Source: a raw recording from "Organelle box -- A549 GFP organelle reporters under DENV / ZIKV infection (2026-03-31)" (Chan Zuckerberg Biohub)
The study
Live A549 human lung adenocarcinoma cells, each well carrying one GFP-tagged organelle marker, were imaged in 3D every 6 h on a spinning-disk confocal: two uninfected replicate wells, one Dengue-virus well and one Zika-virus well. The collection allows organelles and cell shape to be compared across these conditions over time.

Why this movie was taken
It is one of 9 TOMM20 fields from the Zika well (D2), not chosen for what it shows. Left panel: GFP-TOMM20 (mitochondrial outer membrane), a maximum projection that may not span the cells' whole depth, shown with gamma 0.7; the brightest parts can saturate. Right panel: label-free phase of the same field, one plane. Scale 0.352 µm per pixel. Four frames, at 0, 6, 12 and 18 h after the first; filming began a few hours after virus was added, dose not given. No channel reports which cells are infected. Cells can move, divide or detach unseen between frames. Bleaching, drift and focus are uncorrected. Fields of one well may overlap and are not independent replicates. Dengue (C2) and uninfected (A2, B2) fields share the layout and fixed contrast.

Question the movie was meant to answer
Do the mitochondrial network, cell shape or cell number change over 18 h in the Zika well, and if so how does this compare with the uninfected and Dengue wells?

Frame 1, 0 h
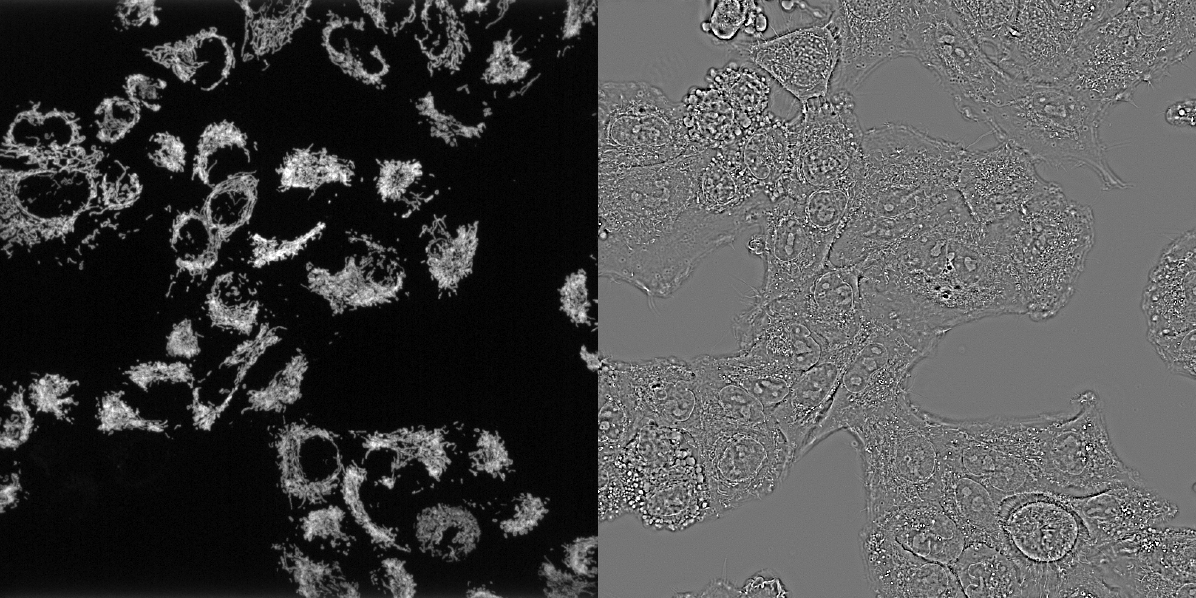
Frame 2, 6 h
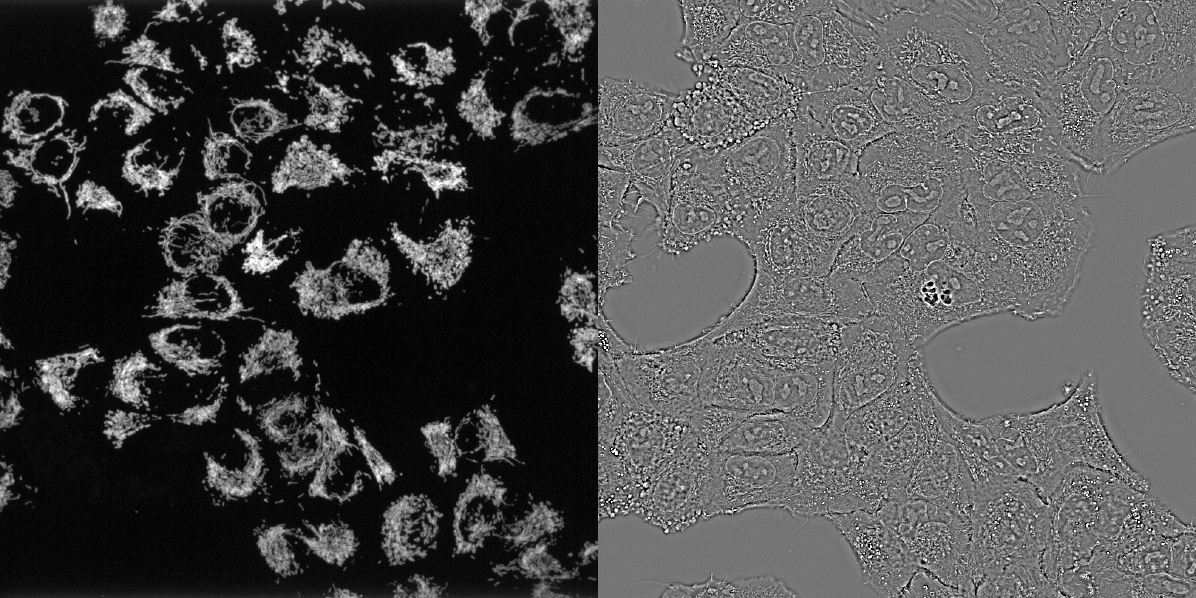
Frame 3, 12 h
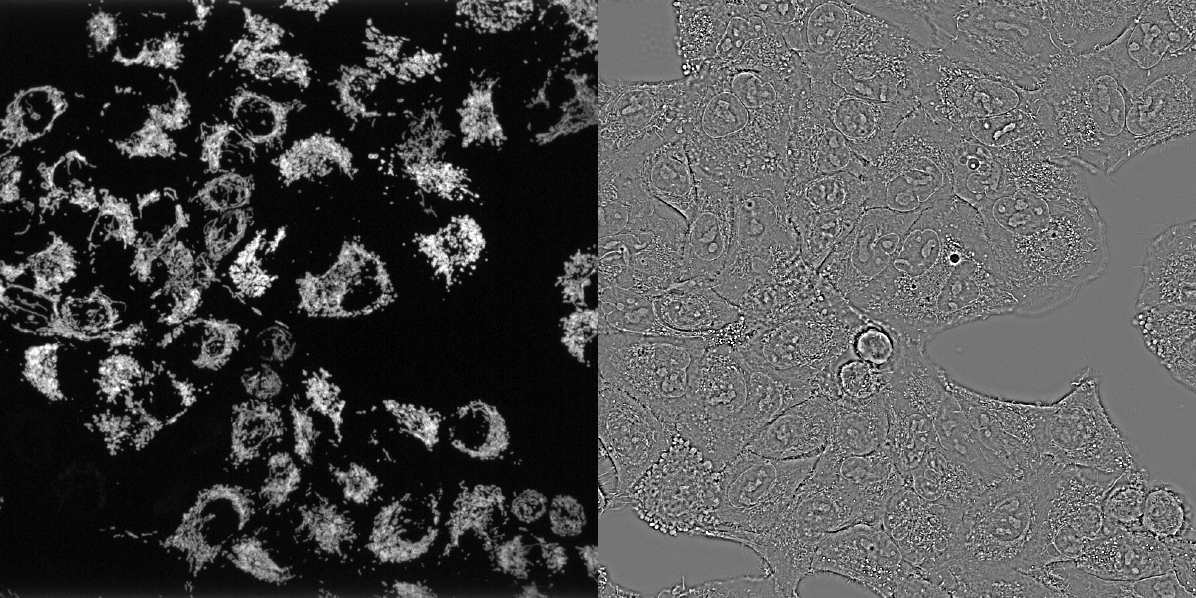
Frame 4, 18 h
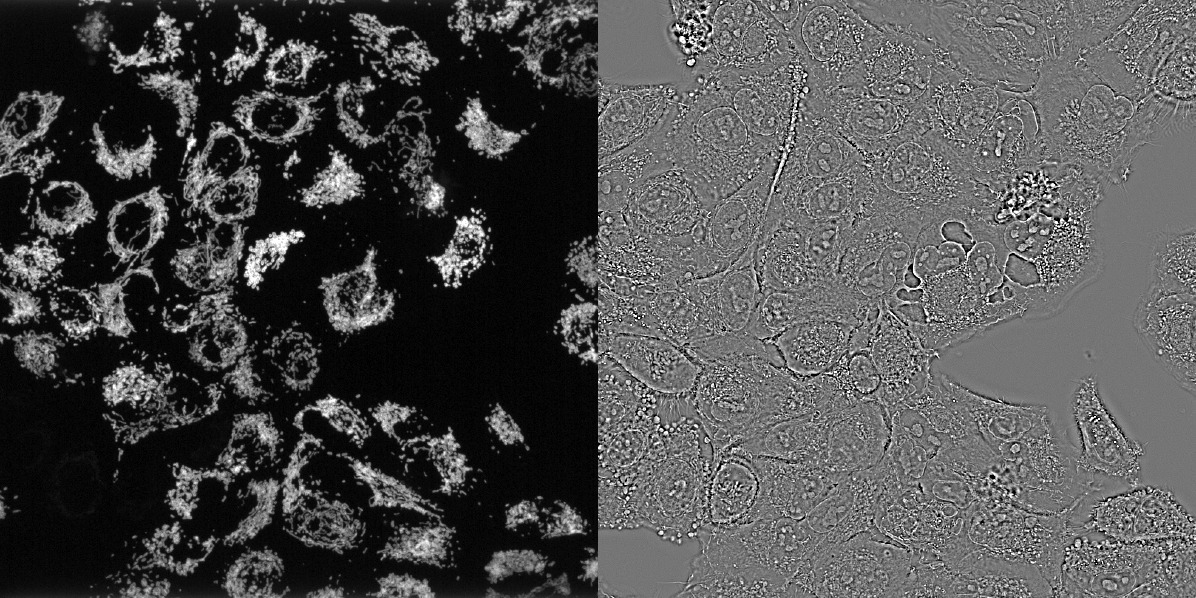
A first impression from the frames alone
Large clear compartments press on nuclei where the dark-vesicle cell had been. Seen: at 18 h several sharply outlined clear spaces lie against nuclei, next to a newly dying body; none were there at 12 h. Per the notes, the largest is about 12 µm across, a second Zika field shows smaller ones, and none stood out in the control or Dengue fields examined. Known: Zika has been reported to cause ER-derived vacuolation in other cells (PMC6971992). Inference: these may be ER-derived vacuoles, swollen macropinosomes or endosomes, or gaps between cells pulling apart. Their position against the nuclei favours intracellular vacuoles but does not prove it.

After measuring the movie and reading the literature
Clear spaces appear beside nuclei in Zika well
In one Zika-virus well, a few lung cancer cells gained large, clear spaces right beside their nuclei in the last 6 hours of filming, in 3 of 3 fields checked against 0 of 4 Dengue or uninfected fields; they are probably swollen compartments inside cells, as known from Zika infection of other cell types, but gaps between cells are not excluded.

The tests that would settle this come first, because they could not be run: no membrane, ER or viral-antigen label, no z-stack and no second Zika well is in these files. So cause, organelle and even intracellular position are inferred.

What is seen is solid. At 18 h, seven sharply outlined clear compartments lie around two or three cells in the right-hand lobe; the largest is about 99 µm², 11 µm in equivalent diameter. The lobe has none at 12 h. Drift is at most 2 pixels. Phase contrast rises with time, and a single plane could hide earlier stages, but these would not invent closed spaces in one neighbourhood. The maximum projection affects only the GFP panel, where mitochondria above or below the plane could seem to border a space.

Two details of the first reading fail. The dark-vesicle cell has not gone: a TOMM20-positive mass remains among the compartments. Contact with nuclei is shown, pressure is not.

The pattern appears in 3 of 3 Zika fields and 0 of 4 Dengue or uninfected fields, one identified by inference. In a shuffled scoring of 89 candidates, 11 clear calls all came from Zika frames at 18 h, none from 16 control or Dengue field-frames. Against this, blinding was imperfect, a strict automatic filter did not separate the wells, and all Zika fields come from one well.

Vacuoles inside cells remain the better reading, at about 65%. The largest compartment sits between a nucleus and the mitochondria beside it, and a ZIKV_7 cell pair carries several around its nuclei. But the top and smallest spaces have little mitochondrial border, some outlines meet in cusps, and in ZIKV_5 clear spaces ring whole rounded cells, which suits gaps or engulfed cells. I had taken loss of mitochondrial signal at three sites as displacement; a control removed that, since 9-21% of bright patches darken in every field and the lobe's own signal moved about 7 µm along each axis. Dark round vesicles are not specific either: they occur in Dengue and uninfected fields.

The nearest known result I opened is a review describing ER-derived vacuoles and paraptosis-like death in Zika-infected cells; related vacuolation is reported in neural progenitors and myoblasts. I found none reported in A549, where a Zika study describes clustered replication vesicles, but the primary vacuolation paper could not be opened. What is left as new is the cell line, timing and position, in one well. The archive's SEC61B, EEA1 and RAB11A wells and z-stacks are the direct test.

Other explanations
1. Gaps between retracting cells, or a cavity around a rounding, dying or engulfed cell: about 30% for the main movie; the better reading for the upper-right ZIKV_5 spaces, which ring rounded cells. For: cusps, polygonal shape, dying body alongside. Against: the largest is wedged between a nucleus and mitochondria; control gaps viewed at the same contrast looked flatter and lacked the continuous bright outline with dark inner rim (by eye). One small clear lens-shaped space in uninfected1_3 is the nearest control look-alike.
2. Swollen macropinosomes, endosomes or lysosomes, if intracellular: about 25%. For: dark round vesicles at 0-12 h at the same place could be precursors. Against: similar vesicles occur in DENV_6 and uninfected1_3. Not separable from ER here.
3. Well effect rather than virus: about 30%; one Zika well.
4. Focus, reconstruction or plane selection making them up: under 5%. It may have sharpened outlines or hidden earlier stages, as phase contrast rises with time.

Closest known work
Nearest opened: PMC6971992, a review stating that time-lapse and electron microscopy showed extensive ER-derived vacuoles in Zika-infected cells ending in paraptosis-like death, citing Monel et al. 2017 EMBO J. Same: Zika, large vacuoles, live imaging. Differs: infection and ER origin were established there and are not here. Monel (PMC5470047) was tried but not in the open collection; whether it tested A549 or Dengue was not checked.
PMC9555206 (opened): cites Monel's cells as HeLa, foreskin fibroblasts and astrocytes; vacuoles in infected neural progenitors, more at 72 h.
PMC7697661 (opened): autophagic vacuoles by EM in neural progenitors.
PMC7508361 (opened): paraptosis-like vacuolation in myoblasts at 48 h by EM, with nuclear alterations.
PMC13288479 (opened): Zika in A549, one-sided clustering of replication vesicles; no match for 'vacuol'.
PMC9431523 (opened): Zika cytopathic effect in A549 by impedance and light microscopy; no vacuole passage returned.
PMC5850360 (opened): Zika strains in Vero, HEK 293T and neural lines.
PMC8121593 (abstract only): Dengue exposure vacuolates monocytes, so vacuolation is not exclusive to Zika.
Left as new: only A549 cells, label-free timing (12-18 h) and position beside nuclei.

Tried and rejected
The strict detector missed the largest compartment and picked control objects: 1-3 per control field at 18 h against 2-6 per Zika field, so it does not by itself separate the wells. The looser detector gave 12, 6 and 7 raw candidates in Zika fields and 3, 4, 4 and 5 in the others at 18 h; most were nuclei or rounded cells, and the 11-to-0 contrast rests on my eye. Blinding was imperfect because I had seen the 18 h frames. It missed a compartment pair beside a ZIKV_5 lower-right nucleus, so counts are lower bounds. Point samples of phase level did not separate compartments from nuclei. Mitochondrial displacement was tested and dropped. Cell counting by GFP bodies merged neighbours (8-21 bodies per field) and was not used, so no fraction of affected cells is given. Nuclear indentation was not measured.

